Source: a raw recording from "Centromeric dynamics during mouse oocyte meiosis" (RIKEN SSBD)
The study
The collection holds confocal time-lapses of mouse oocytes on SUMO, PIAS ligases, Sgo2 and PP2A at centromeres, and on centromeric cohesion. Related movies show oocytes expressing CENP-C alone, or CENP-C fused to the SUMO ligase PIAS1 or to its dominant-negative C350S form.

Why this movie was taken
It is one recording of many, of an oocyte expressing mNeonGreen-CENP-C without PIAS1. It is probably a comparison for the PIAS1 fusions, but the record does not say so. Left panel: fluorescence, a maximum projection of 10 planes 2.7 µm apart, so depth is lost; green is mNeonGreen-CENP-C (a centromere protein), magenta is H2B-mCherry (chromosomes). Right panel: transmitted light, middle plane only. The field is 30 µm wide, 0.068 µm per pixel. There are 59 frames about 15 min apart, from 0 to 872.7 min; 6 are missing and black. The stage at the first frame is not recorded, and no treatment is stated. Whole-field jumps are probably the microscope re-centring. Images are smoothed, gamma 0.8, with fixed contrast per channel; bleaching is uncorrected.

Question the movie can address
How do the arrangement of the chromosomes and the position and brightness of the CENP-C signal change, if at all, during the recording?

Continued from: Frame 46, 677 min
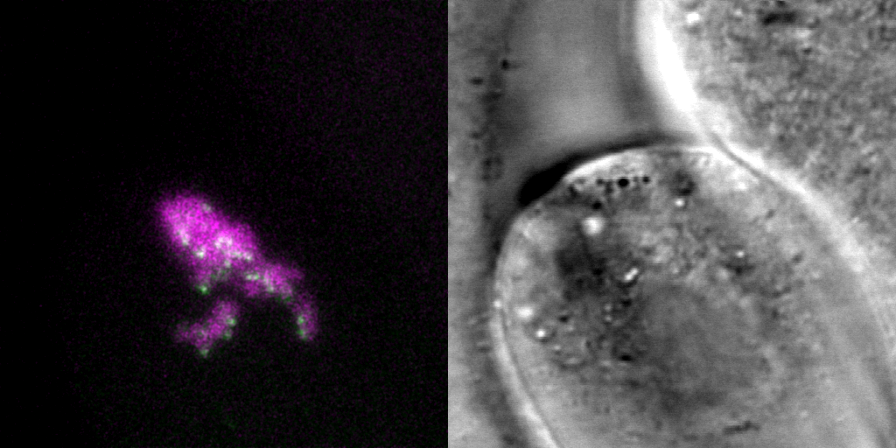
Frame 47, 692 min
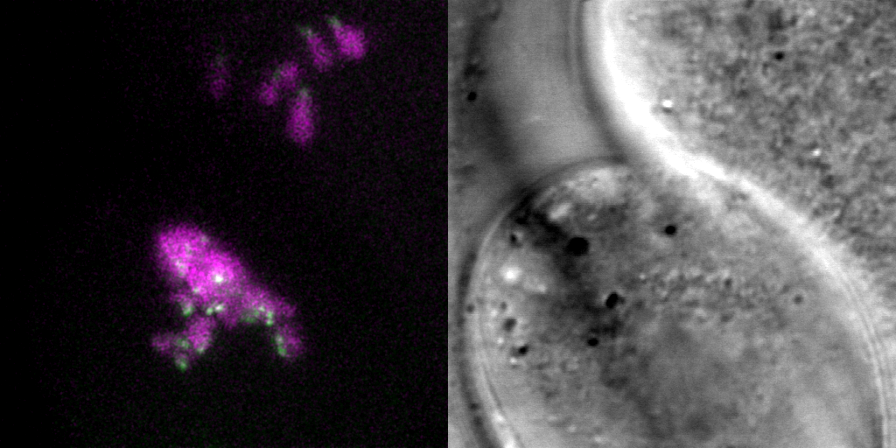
The polar body keeps drawing its chromosomes into one mass. The lower group, separate at 677 min, now touches the main mass in projection, and the set has shortened from roughly 14 to 12.5 µm. As other outliers merged earlier, continued gathering is likely, though rotation could also close this gap. Sharp CENP-C foci still line the side of the mass and tail facing the granule-poor zone, which fits a residual spindle there. The lower group's foci now face that zone less consistently, so the evidence remains weak, and no bipolar plate has formed.

Five or six of the oocyte's retained chromosomes have come back into view, probably through a shift in the imaged depth. They remain condensed, separate and elongated, with no nucleus evident. Most carry dim CENP-C signal at one end, on the side away from the polar body, as expected for telocentric dyads with similarly directed kinetochores. This suggests ordering by microtubules, but with most of the set unseen, it cannot establish metaphase II.

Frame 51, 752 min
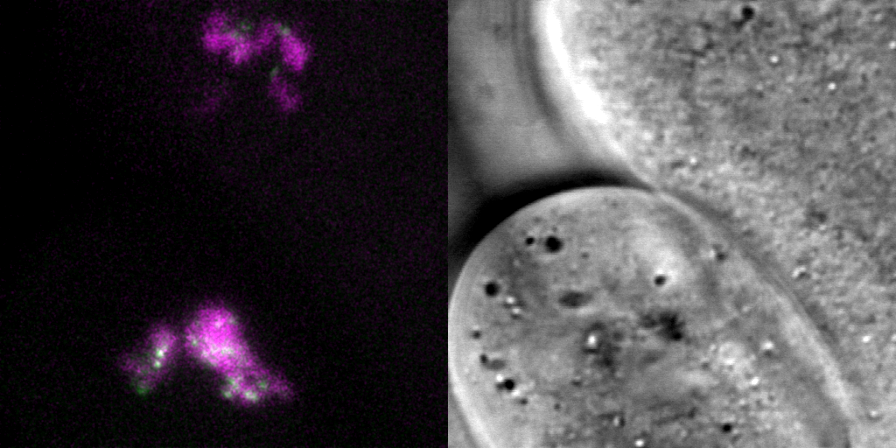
The polar body's chromosomes now form two separate clusters, which argues against the steady merging I favoured. Through 737 min the lower group stayed in contact with the main mass in projection, but at 752 min a narrow gap separates them. The main column shortened gradually from about 12.5 to 11 µm, then abruptly to about 9 µm. Granules and droplets rearranged in that same last step, and the oocyte's chromosomes re-entered view, so rotation or a depth shift probably explains much of the change, though a real split remains possible. The lower group's contact at 692 min may therefore have been superposition.

Both clusters keep sharp CENP-C foci, but the granule-poor zone they faced is no longer distinct, so support for a residual spindle is weaker. No orderly sister separation is evident.

About six retained oocyte chromosomes remain condensed and form a loose arc rather than a plate. Several still carry dim CENP-C at the end away from the polar body, so this orientation may be real, but meiosis II staging remains uncertain.

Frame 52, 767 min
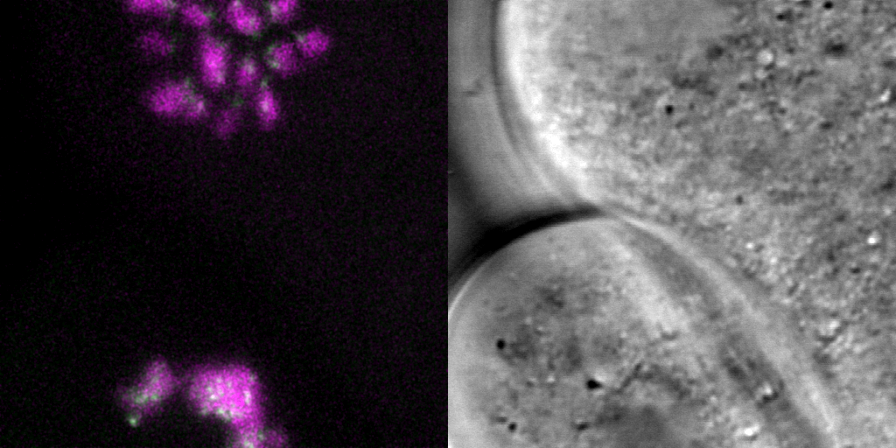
The oocyte keeps its retained chromosomes condensed and individual, with about 13 H2B bodies now visible over a group roughly 13 µm wide that the field edge still cuts. Most of the newly seen bodies probably entered through a shift in depth, since droplets and cell outlines changed together, so this is not a sudden scattering.

Several outer chromosomes carry their CENP-C foci toward the middle of the group, with arms outward, on the flank as well as nearest the polar body. The orientation away from the polar body that I described earlier may therefore have been only one side of this radial pattern. Part of the group overlies a smooth, granule-poor zone, so a meiosis II spindle there is probable. A prometaphase II array and a plate seen end-on both fit; sisters show no separation. CENP-C is dim here, perhaps from depth.

The polar body still holds two clusters with a narrow gap, making brief superposition at 752 min less likely, but a true split remains unproven.

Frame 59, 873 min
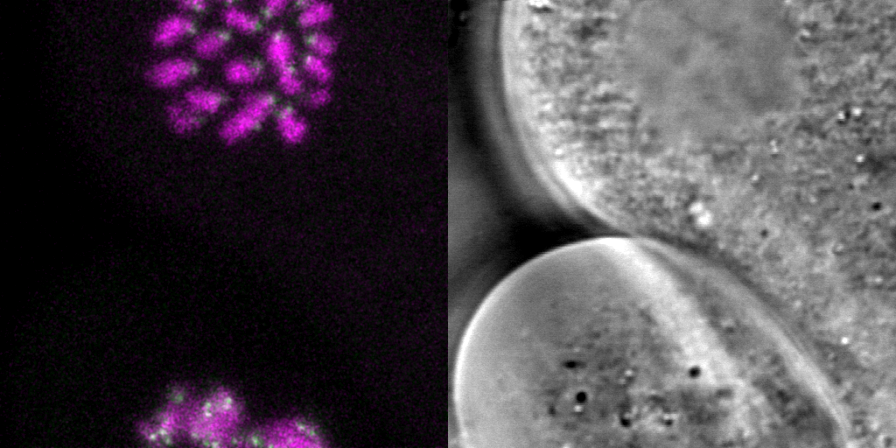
The oocyte has probably assembled a meiosis II spindle seen nearly end-on, and its retained chromosomes look close to metaphase II. A rounded, granule-poor zone about 12 µm wide becomes distinct from about 782 min, and a similarly wide chromosome group largely overlies it. One faint chromosome was isolated beyond the group at 797 min; from 813 to 843 min faint outermost bodies adjoined it, and by 873 min its outline is more compact. This suggests late congression, although depth shifts also bring chromosomes in and out. About 18 condensed bodies are now resolved, many with arms outward and CENP-C foci inward, supporting the radial pattern. Without a side view, late prometaphase II cannot be excluded. There is no sister separation; in other mouse oocytes, Emi2 holds metaphase II until fertilisation.

The oocyte's foci and its H2B have both brightened by about a quarter since 767 min, so a change in depth or focus probably explains that gain. Relative to H2B, though, its brightest foci remain about half as bright as in metaphase I. Each may now be one sister's centromere rather than a fused pair, but some CENP-C loss cannot be excluded.

The polar body's two clusters became touching lobes by 797 min, so their gap did not mark a lasting split. They retain scattered CENP-C foci but form no plate.

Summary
The oocyte used one long spindle-driven programme to halve its homologues while keeping sister chromatids together. At 0 min it was arrested in prophase I, with CENP-C in about six clusters, most near the nucleolus, over a diffuse nuclear pool. The germinal vesicle broke down between 15 and 45 min, and condensation separated the bivalents by 75 min. Arms were pushed outward by 135 min; by 226 min many bivalents lay along a probable bipolar axis, with homologous centromeres 5 to 7 µm apart. The belt tightened by 256 min, loosened, then approached metaphase I by 451 min near the cortex. Anaphase I began, and a polar body protruded, between 466 and 497 min, roughly 7 to 8 hours after breakdown. The retained chromosomes packed during telophase, stayed condensed and spread again by 602 min. By 873 min they formed a radial array over a rounded, granule-poor zone, probably a meiosis II spindle near metaphase. The polar body's chromosomes remained in a disordered mass.

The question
The movie answers the arrangement and position parts well, and brightness in relative terms. Chromosomes went from decondensed chromatin (0 min) to stretched, aligned bivalents (226 min), a one-sided anaphase or telophase plate (512 min), and a probable meiosis II array (873 min). CENP-C went from a few clusters to many foci, at opposite ends of bivalents (226 min), on the plate's inner side (512 min), and then mostly inward in the radial group (873 min). Foci kept roughly the same brightness through meiosis I. Afterwards the oocyte's brightest foci were about half as bright relative to H2B; resolved sisters, depth or some loss could explain this. CENP-C on the arms changed much more: relative to H2B it fell about five-fold from 45 to 316 min, rose about 2.6-fold by 497 min, and dropped again by 572 min. Depth, bleaching and refocusing prevent absolute measurement. One oocyte cannot show what PIAS1 changes.

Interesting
1. CENP-C haze covered chromosome arms at 45 min and again from 497 to 557 min, falling afterwards each time. The rise and fall make bleed-through and bleaching poor explanations. A sibling oocyte expressing the PIAS1(C350S) fusion also lost arm signal after breakdown and regained about two-fold at anaphase; one expressing the PIAS1 fusion showed the loss but only a slight, brief rise. Off-centromere binding may be limited by CDK1 or be an overexpression effect. Confidence is high for the pattern here, low for the cause. Test with endogenously tagged CENP-C and timed CDK1 inhibition.

2. Hazy patches lay at the edge of the germinal vesicle from 0 min and later beyond both sides of the bivalents, rotating with them (406 to 466 min). This resembles MTOCs, which stretch along the envelope and later merge into two poles (PMC4501430). However, the patches have the same shape, more faintly, in the H2B channel and were not seen in the two sibling oocytes with PIAS1 fusions, so autofluorescent material near the poles is at least as likely as CENP-C. I am fairly sure they follow the poles, but unsure of their identity. Test with pericentrin or tubulin labelling and uninjected oocytes.

3. The polar body's chromosomes stayed condensed and clumped, keeping CENP-C foci, while the oocyte's set became ordered (647 and 873 min). The polar body may lack a competent spindle despite persisting centromeres. The contrast is clear, though projection blurs the clump's structure; the cause is a guess. Test with live tubulin imaging, outer-kinetochore markers and complete z-stacks of many pairs.

